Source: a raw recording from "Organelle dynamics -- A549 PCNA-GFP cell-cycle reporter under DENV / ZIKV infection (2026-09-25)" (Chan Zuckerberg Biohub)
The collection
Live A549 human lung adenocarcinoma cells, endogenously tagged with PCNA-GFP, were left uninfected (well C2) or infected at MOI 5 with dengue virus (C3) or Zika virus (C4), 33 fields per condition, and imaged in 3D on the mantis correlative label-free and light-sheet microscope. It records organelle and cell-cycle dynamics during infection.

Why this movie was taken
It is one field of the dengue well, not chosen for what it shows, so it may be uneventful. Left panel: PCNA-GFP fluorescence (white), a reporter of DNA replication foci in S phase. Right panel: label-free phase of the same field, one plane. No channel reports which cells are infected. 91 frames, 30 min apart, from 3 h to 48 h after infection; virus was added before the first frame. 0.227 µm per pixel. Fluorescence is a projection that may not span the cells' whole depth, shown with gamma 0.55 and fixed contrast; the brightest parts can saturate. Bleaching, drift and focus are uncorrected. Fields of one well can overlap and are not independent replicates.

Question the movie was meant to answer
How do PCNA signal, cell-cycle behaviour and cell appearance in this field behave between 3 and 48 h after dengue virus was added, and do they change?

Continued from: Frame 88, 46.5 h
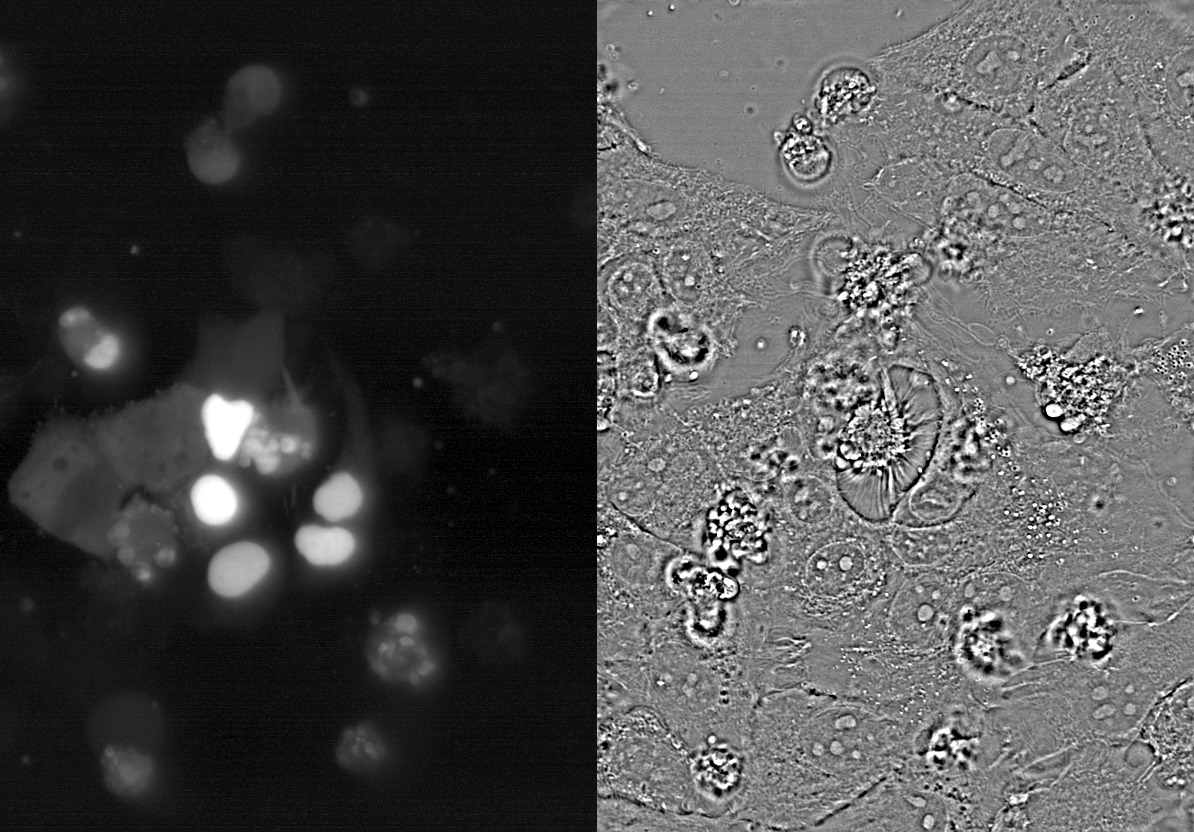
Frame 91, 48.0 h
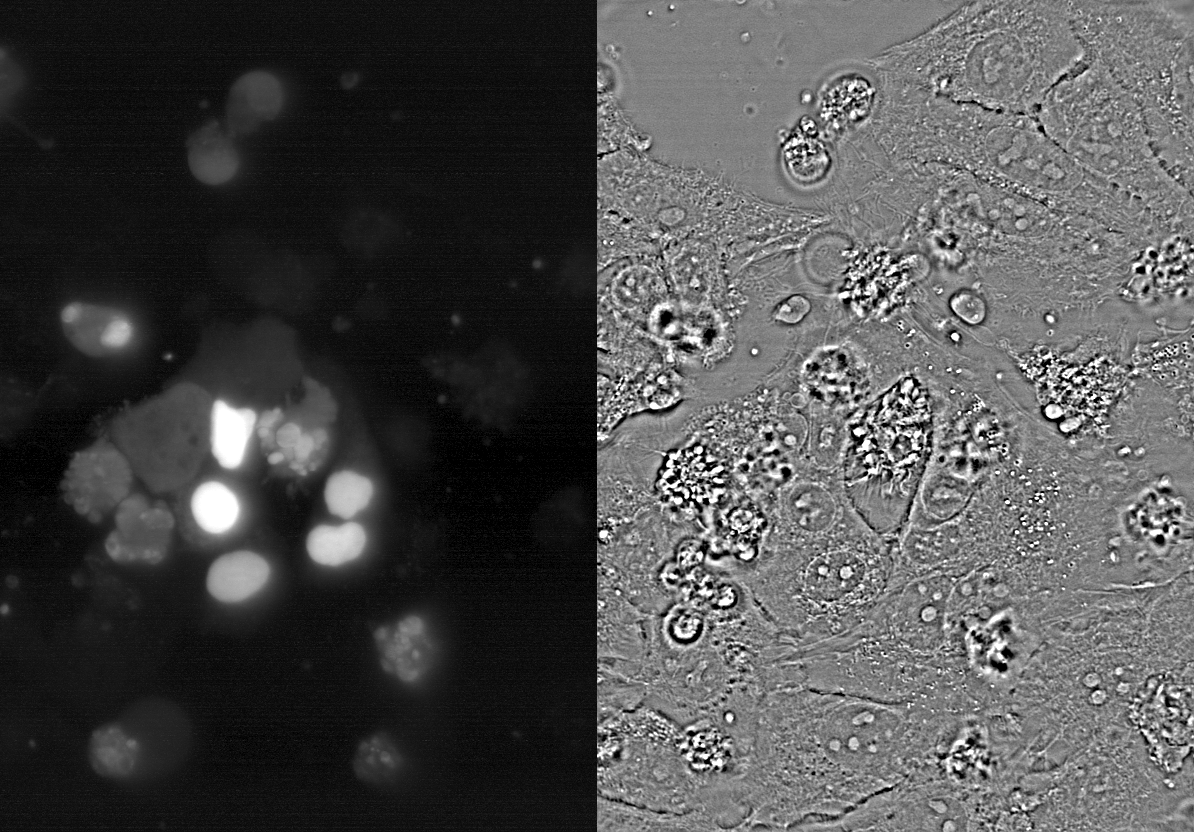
Late death now reaches the left cell's lineage. The outer of the two left daughters is flat at 46.5 h, blebs and pulls in its edge by 47.0 h, and is a compact bleb-covered ball by 47.5 h, about 20 h after birth. Apoptosis is likely, although its GFP was never clearly nuclear and so cannot show nuclear breakup. Her sister stays spread with diffuse PCNA, so poor import or retention alone did not set the time of death.

The dying ER-like cell's fragments swell into larger rounded bodies as its granular remains refill the retracted space, more consistent with late-stage death than recovery. Its five relatives keep smooth bright nuclei.

The movie ends with no visible replication foci in this field. Three uninfected fields imaged the same way still hold focus-bearing nuclei at 48 h and show few dying cells, whereas two other fields of the dengue well also end without clear foci and full of granular remnants. Imaging alone is therefore an unlikely cause, and a dengue effect is the simplest reading. It stays unproven, because each condition is one well and no infected cell is marked.

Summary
PCNA loads onto DNA as replication forks fire, so PCNA-GFP foci mark S phase and smooth nuclear signal marks G1 or G2. Two nuclei were replicating at 3 h; both finished S phase and entered mitosis by 14.5–16 h. The lower-left one divided into G1-like daughters, while the isolated one gave two blebbing bodies that swelled and probably died from 17.5 h. The left cell entered S phase at 7.0 h, left it at about 22 h and divided by 27 h. A lower-margin PCNA cell divided at 14–15 h. One daughter fragmented by 24 h; the other entered S phase at 19.5 h, lost its foci at 24–26 h, showed weaker speckles until about 34 h and died at 43–43.5 h without visible mitosis. Unlabelled cells also divided from 6.0–6.5 h onward.

Two cells with ER-like GFP divided by 12 and 15 h; their descendants' GFP became strongly nuclear by 27 h, and two divided again by 34.5 and 40.5 h. Apoptosis-like death became more frequent from about 24 h and reached several tracked lineages by 48 h, while other cells kept intact nuclei.

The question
Largely. In this dengue well, PCNA and cell behaviour clearly change: focus-bearing nuclei (3 and 16 h; weak speckling at 27 h) give way to none at 48 h, while blebbed, shrunken cells accumulate (compare 16, 38 and 48 h). Cells still divided as late as 40.5 h, with another probable division at 43.5–44 h, so there was no uniform cell-cycle block.

Uninfected fields under the same imaging behave differently. Three of them still have focus-bearing nuclei at 48 h, and granular, refractile cells cover roughly 1–6% of the field, against about 15–18% here and in two other dengue fields. Imaging stress alone is therefore an unlikely explanation. Dengue is the simplest cause but is not proven: each condition is one well, fields may overlap, PCNA-positive cells are few and no cell is known to be infected.

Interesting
1. In one lineage, GFP moves from ER-like membranes to nuclei without foci: the nuclear-to-cytoplasmic ratio is about 0.7 at 9–11 h, 2.4 at 18.5 h and 18 at 27 h. An ER-anchored reporter cut by dengue protease behaves this way elsewhere, entering nuclei from about 8 h [PMC9640912], and no such cells were noticed in sampled frames of the three uninfected fields. If so, these cells were infected yet kept dividing. The shift is clear; the cause is a guess. Check the construct list, stain for NS3, and add an NS2B-NS3 inhibitor.

2. The left cell's daughters kept diffuse PCNA for about 20 h, until one died and the movie ended. Its mother's 15 h S phase was normal, since uninfected cells here take about as long. Uninfected daughters, and those born here by 17 h, regain nuclear PCNA within about an hour. Dengue protease degrades nucleoporins in other cells [PMC7354628], so a transport defect is possible, though ER-like cells still imported GFP at 34 and 41 h. Compare more lineages, using an NLS reporter with Nup98 and lamin staining.

3. The lower-left sisters died about 20 h apart (24.0 and 44.5 h), the survivor staying G1-like for 28 h, whereas tracked uninfected daughters entered S phase 6–12 h after birth. Unequal viral load or stress signalling might set arrest and time of death. The fates are well supported, the mechanism unknown. Combine a caspase reporter with viral RNA and p21 staining.

